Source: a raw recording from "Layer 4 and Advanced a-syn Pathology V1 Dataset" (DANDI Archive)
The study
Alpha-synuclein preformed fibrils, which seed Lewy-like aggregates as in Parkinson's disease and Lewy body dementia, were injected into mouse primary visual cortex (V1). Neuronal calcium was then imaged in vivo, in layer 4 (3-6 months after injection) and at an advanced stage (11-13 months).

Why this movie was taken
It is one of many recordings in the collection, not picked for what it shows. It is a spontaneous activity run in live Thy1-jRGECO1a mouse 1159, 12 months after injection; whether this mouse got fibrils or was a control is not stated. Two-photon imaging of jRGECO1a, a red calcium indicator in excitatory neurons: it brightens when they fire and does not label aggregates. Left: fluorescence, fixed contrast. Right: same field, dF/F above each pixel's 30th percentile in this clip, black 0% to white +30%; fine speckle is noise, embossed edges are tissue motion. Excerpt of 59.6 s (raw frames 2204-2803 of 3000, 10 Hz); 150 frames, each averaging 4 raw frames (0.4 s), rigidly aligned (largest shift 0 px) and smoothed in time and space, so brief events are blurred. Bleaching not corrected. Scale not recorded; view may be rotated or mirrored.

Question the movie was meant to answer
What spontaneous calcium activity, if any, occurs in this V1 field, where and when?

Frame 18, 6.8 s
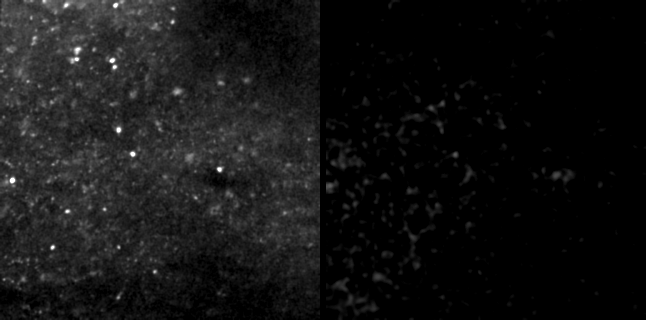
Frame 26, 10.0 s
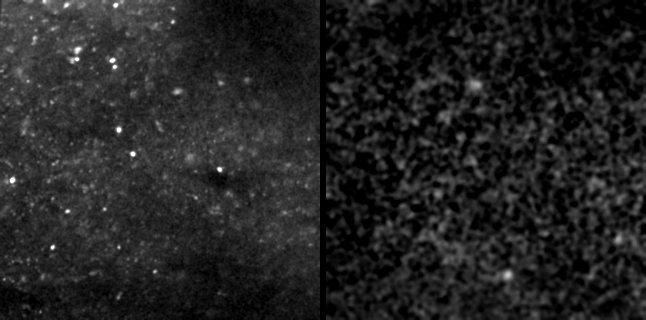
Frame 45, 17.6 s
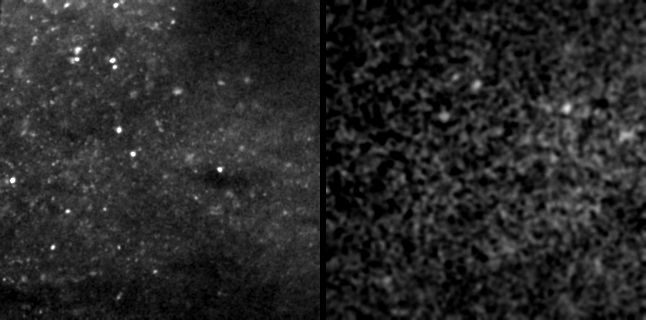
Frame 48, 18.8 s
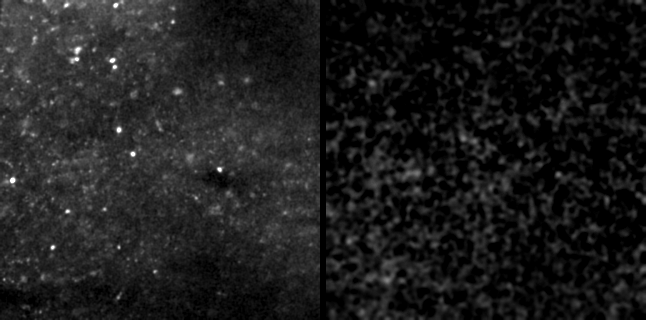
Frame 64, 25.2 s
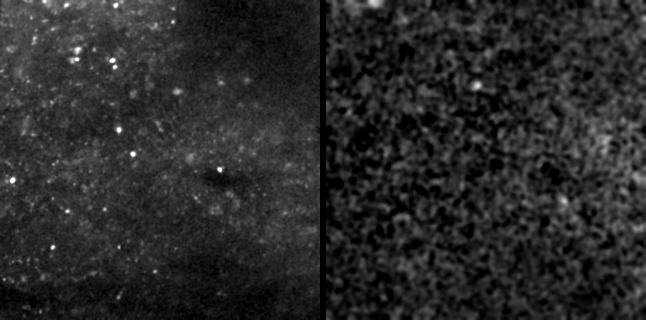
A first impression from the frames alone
One source stands out while the network falls or lies silent. Frames: a spot at what looks like one site is visible at 6.8 s as the field collapses, at 18.8-20.4 s into the field-wide trough, and strongly at 35.2-36.8 s, when its surroundings are below baseline. It is also active at 12.8-13.6 s and 33.6 s with neuropil raised, and absent at 44 and 54 s, so the link is a tendency. Known: cortical neurons differ in coupling to population activity, and some are weakly or negatively coupled. Inference: this may be a weakly coupled or opposite-phase neuron or process. Alternatives: troughs make any source easier to see, and it lies near a probable vessel, so a change in vessel diameter could uncover a bright structure.

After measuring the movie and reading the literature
Active spot shows no clear link to network
A tiny spot in mouse visual cortex brightened ten times in one minute, but four of the ten came when the surrounding tissue was high and only three when it was low, so no preference for quiet moments could be shown.

The test that would settle this, coupling over all 3000 raw frames, cannot be run here; the tests possible on the 60 s excerpt do not support the proposed link to network lows.

The source itself is real. Beside the small central shadow, about 14 px from its bright punctum, a spot some 5-6 px wide brightens repeatedly at one place; five event centroids agree within 0.7 px. It is visible in the plain fluorescence panel. Its peak slightly exceeds the best of about 400 random spots and is twice their 99th percentile. Seven neighbouring puncta stay within 0.08 at two of its peaks, and shadow area is ordinary then, so motion or an uncovered static structure is unlikely; vessel diameter and focus were not measured directly. That it is a thin excitatory process is inferred.

Its timing does not follow network lows. Of ten bouts, three peak in the lowest quarter of distant neuropil and four in the highest. Of four deep troughs, one (20 s) holds a bout peak, one (6.8 s) only the tail of a bout that began with neuropil high, and two nothing. The largest event, at 36.0 s, rides on a mild dip. The first reader's phrase 'a tendency' is therefore not shown. Correlation is -0.01, mid-null, and -0.015 in the active first 38 s.

Results against a clean 'uncoupled' reading: without background subtraction r is +0.27, at the upper edge of its null; one of eight trough variants reaches p = 0.04, uncorrected; and among the 14 strongest sources this one is least coupled and has the highest trough-minus-rest value. Correlation with nearer neuropil is about -0.2, untested. Injected coupling of |r| 0.2 escapes the test. So weak coupling of either sign stays open. It is no clear outlier: 48th of 140 candidates, with 6 of 14 strong sources within |r|<0.1.

Processing matters. The 30th-percentile dF/F blackens the surroundings in troughs and makes any active spot stand out; this can produce the impression, not the spot. Averaging four frames plus 1-2-1 smoothing merges brief events and stretches the tail at 6.8 s; a one-minute excerpt with ten bouts gives wide nulls (+/-0.2).

Elsewhere, strong sources without detectable coupling occur in 3 of 4 other movies (0 of 3 sources in the fourth). This source could not be re-found in the mouse's other two runs, which show different fields.

The nearest paper opened, PMC6557841, describes V1 pyramidal cells ranging from soloists to choristers; PMC5519560 describes the coherent neuropil background. Nothing new remains beyond one more example, and as this mouse's injection is unknown, nothing follows about alpha-synuclein. The reader's 'weakly coupled' reading is compatible with the data; 'opposite-phase' is not supported.

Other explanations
1. Weakly anti-coupled (opposite-phase) source: about 6%. For: bouts at the 4th, 16th and 18th percentiles; p 0.04 in 1 of 8 variants. Against: 4 of 10 bouts in the highest quarter; r -0.013; 2 of 4 deep troughs empty.
2. Weakly positively coupled source: about 6%. For: r +0.27 unsubtracted. Against: vanishes with either background subtraction (r -0.01).
3. Vessel calibre or shadow uncovering a static structure: about 4%. For: lies at the shadow edge; shadow brightness dips near 36 s. Against: shadow area vs D r -0.15, area ordinary at 33.6 s (151) and 35.2-36.8 s (108-134; usual 129 +/- 26); a ring avoiding the shadow gives the same result. Shadow area is a threshold proxy, not a vessel diameter.
4. Motion or focus: about 2%. Punctum centroid SD 0.15 and 0.08 px, r with D 0.07 and 0.05; 7 control puncta r -0.09 to +0.28, each at most 0.08 at the two tested peaks. The +0.28 and +0.23 were not tested against a null; axial shift was not measured directly.
5. Noise, display artefact or a non-neuronal source: about 2%. Visible in the fluorescence panel; glia not tested.

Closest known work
Nearest: PMC6557841 (opened at passages): mouse V1 two-photon; spontaneous activity of pyramidal cells ranges continuously from weakly coupled soloists to choristers. Same: area, method, weakly coupled units. Differs: identified cells, coupling among cells, not one unidentified process against neuropil. Left as new: nothing beyond one further example in a small process, in a mouse of unknown treatment.
PMC7224697 (opened at passages): diverse population coupling, citing Okun et al. 2015 (not opened). PMC5519560 (opened at passages): V1 neuropil coherent over 200 um while cell-to-cell correlations are much weaker. PMC6181368 (opened at passages): jRGECO1a accumulates in lysosomes in these Thy1 lines; may explain static puncta (inference). PMC8643497 (opened at passages): fibril-seeded S1, pairwise correlation raised during whisking only; not comparable as injection is unknown here. PMC13171287 (opening only): soloists and cortical state in macaque.

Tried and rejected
Not supporting a link to lows: circular-shift correlation and low-quartile tests on whole clip and t<38 s, bout-percentile test, per-trough count; lags +/-3.2 s gave -0.18 to +0.25 without nulls. Not supporting artefact: shadow area, punctum position, control puncta, alternative ring. Floor clipping: 0% of source and 0.8% of ring pixels. Corrected from the first draft: 'strong uncoupled sources in 4 of 4 other movies' used weak candidates; with the strict threshold it is 3 of 4. 'Half the main bursts in highs' is now 4 of 10, or 3 of the 5 largest. Could not be run: raw 10 Hz trace over all 3000 frames, vessel diameter, axial position, same source in another run.

